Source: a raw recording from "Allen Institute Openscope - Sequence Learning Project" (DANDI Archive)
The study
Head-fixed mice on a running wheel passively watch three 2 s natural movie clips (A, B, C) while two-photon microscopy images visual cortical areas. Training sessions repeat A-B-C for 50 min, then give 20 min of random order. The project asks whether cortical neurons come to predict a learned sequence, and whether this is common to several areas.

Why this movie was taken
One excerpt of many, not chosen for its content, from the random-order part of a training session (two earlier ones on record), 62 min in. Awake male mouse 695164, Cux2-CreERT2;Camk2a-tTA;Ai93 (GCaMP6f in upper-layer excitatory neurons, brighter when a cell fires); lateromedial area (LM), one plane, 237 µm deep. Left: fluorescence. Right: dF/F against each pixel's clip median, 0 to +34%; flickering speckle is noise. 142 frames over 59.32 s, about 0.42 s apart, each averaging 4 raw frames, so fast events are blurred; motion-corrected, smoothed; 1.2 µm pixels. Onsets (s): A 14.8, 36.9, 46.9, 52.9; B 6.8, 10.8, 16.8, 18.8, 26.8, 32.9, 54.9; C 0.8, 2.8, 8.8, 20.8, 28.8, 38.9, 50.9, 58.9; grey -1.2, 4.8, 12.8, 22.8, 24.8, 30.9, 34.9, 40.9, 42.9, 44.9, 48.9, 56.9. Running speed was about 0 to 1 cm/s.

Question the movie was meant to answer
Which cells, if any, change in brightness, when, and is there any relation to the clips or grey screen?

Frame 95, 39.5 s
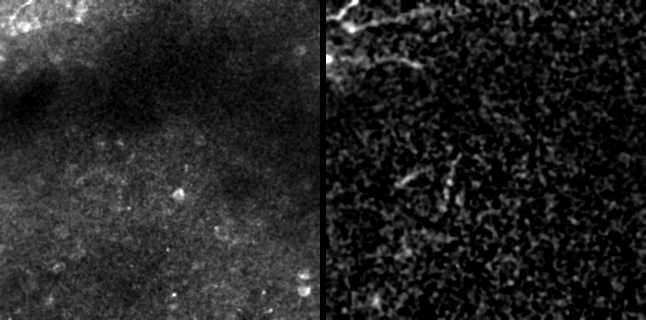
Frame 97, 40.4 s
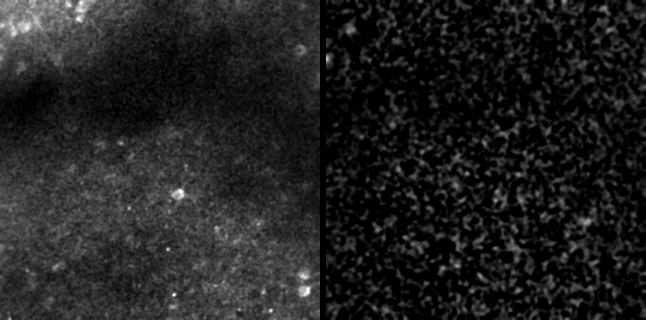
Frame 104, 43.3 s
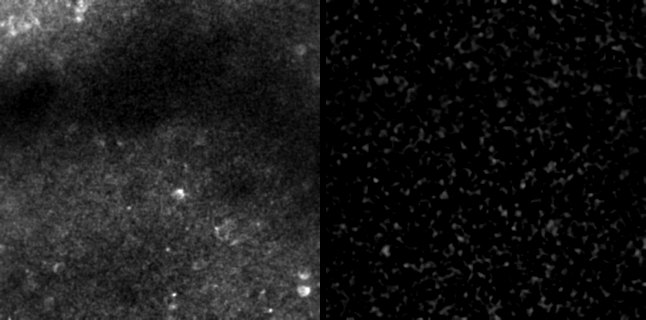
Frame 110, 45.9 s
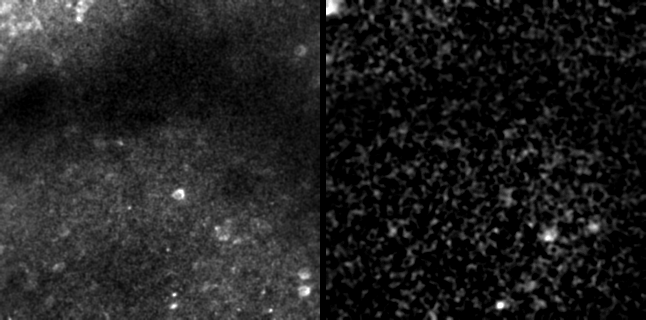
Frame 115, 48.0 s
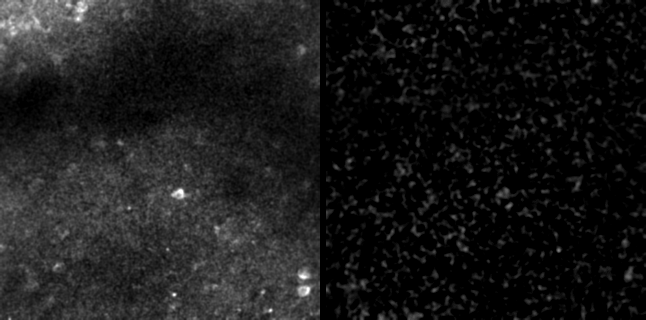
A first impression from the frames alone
The two most widespread events both follow clip A when B does not come next. Seen: from the listed onsets, A is followed by B twice (16.8 and 54.9 s), by C once (38.9 s) and by grey once (48.9 s). After A then C, several separate processes lit together at 39.5 s. After A then grey, an unusual cluster of cells fired from 49.2 to 50.9 s. In the two A-then-B cases the sampled B frames (18.1, 55.1 and 55.5 s) had no prominent active cell. Background: the mouse had just watched about 50 min of A-B-C, so B was the trained successor of A. Inference: population activity may rise when the expected B is replaced or omitted, which is the signal the project looks for. The notes said prediction cannot be judged in random order, but random order supplies exactly these matched transitions. This is two cases against two, found after the fact, and stimulus identity differs between them.

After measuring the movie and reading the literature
Busy moments after clip A: surprise not shown
Two bursts of activity in a mouse visual area came when clip A was not followed by its usual successor B, but there is one case of each, B was usually quiet here whatever came before it, and the same comparison failed in three of five other movies, so one minute cannot show that the brain was surprised.

The test this claim needs, the whole random block with each clip compared with itself after different predecessors, could not be run. In this minute there is one A-then-C and one A-then-grey.

The first reader saw two busy moments in LM when A was not followed by B and suggested a broken expectation. The moments are real: fine processes at 39.5 s, and cell bodies at 49.6-50.5 s, without image movement. Being the two most widespread depends on the measure. Bright-patch counts nearly support it; active area and recruited sites put clip C after grey first.

The two A-then-B slots were nearly silent, but so was B after four of five other slots, and A in four of four. C and grey carried about four times as much (p<0.001). As A's other successors here were C and grey, identity alone could produce the contrast. That grouping was made after looking and holds in the training movies of this mouse, not in AM, PM or before training, so it describes these fields only.

Single cells support it. One responded in 7 of 8 C slots and not otherwise, confirmed on halves of the clip not used to choose it; after A it was below its average. Another fired in 7 of 7 later grey slots whatever came before, though in 1 of 4 earlier ones.

Some measurements go the other way. C after A was busier than C after B in 3 of 3, grey after A was second of 11 grey slots, and five of six traced cluster sites fired in that slot alone. With one case each, the smallest attainable p is 0.09-0.14, so surprise is neither shown nor excluded.

Other movies repeat the direction in 2 of 5 and reverse it in 3. Without the discovery movie the matched effect is absent (p 0.45-0.66).

A different pattern is left as a lead. B after A fell in the lower half of B slots in 6 of 6 cases in sessions recorded after A-B-C repeats, and in 0 of 4 elsewhere. It suggests less activity for the expected rather than more for the unexpected. It is post hoc, AM shows little once other transitions are included, PM reverses, and stronger responses after grey contribute.

Omission responses without substitution errors after sequence training are published for V1 (PMC10849505). No paper from this dataset was found. The cause of the cluster at 49.6 s is untested.

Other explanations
1. Surprise or omission burst after A (about 10%). For: the matched comparisons with after-B slots and the five one-slot sites. Against: 1 case each; grey->C slot busier; reversal in 3 of 5 movies; excluding this movie, identity-matched p 0.45-0.66.
2. The trained successor is quieter (about 15%). For: B after A is in the lower half of B slots in 6 of 6 cases in the four movies recorded straight after A-B-C repeats, and in the upper half in 4 of 4 in the two movies without same-day repeats; all trained transitions in the two LM training movies d=-0.85, 8 slots, 0 of 600 circular shifts; without main d=-0.60, p=0.017, 9 slots. Against: post hoc, many tests; against clip predecessors only, LM p=0.048, without main 0.12; grey->clip is raised in LM (release from adaptation); AM d=-0.01; PM reversed, +0.75; C after B without main p=0.25-0.41.
3. Spontaneous fluctuation or arousal (about 8% as sole cause). Running was near zero; pupil and eye position are unavailable.
4. Motion or display artefact (<2%): checks.

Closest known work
Nearest: PMC10849505 (passages read). Same: passive multi-day sequence training, L2/3 two-photon, omission and substitution tests, pre-training baseline. It finds elevated activity at omission and no significant substitution error. Differs: V1, a held image rather than grey, many cells and trials. Left as new here: only LM with natural clips, and that is not established.
Also passages read: PMC9981605, larger V1 gain to unexpected gratings; PMC12803279, V1 deviance separated from adaptation; PMC12094227, no discernible omission spiking in visual cortex, a ramp instead; PMC8397750, sparse, time-locked, gain-variable V1 movie responses, like the C cell. Abstract only: PMC11787536.

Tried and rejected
Motion, drift, repeated frames: none. Frame-wide brightness (about 2%) was removed before scoring. Thresholds z 4-8 with A->not-B v A->B: main p 0.16-0.17, so not significant even unmatched. Pooled unmatched: two LM training movies p=0.036, four training sessions 0.03, without main 0.18. Identity-matched LM pooled p=0.07-0.10, 5 slots, leaning towards the claim. Pre-training A->B was high (20 sites at 16.8 s), opposite to main and compatible with learning. Placebo reverse and same transitions null; grey->clip raised in LM. Averaging: four raw frames per frame and 0.9-1.5 px smoothing merge fast events, so 'together' means within 0.42 s; it cannot create separate bright cells. The ratio panel inflates dim pixels, hence the differing blob and area rankings. Excerpting to one minute of 20 leaves 1-2 cases and is the likeliest source of the apparent pattern.

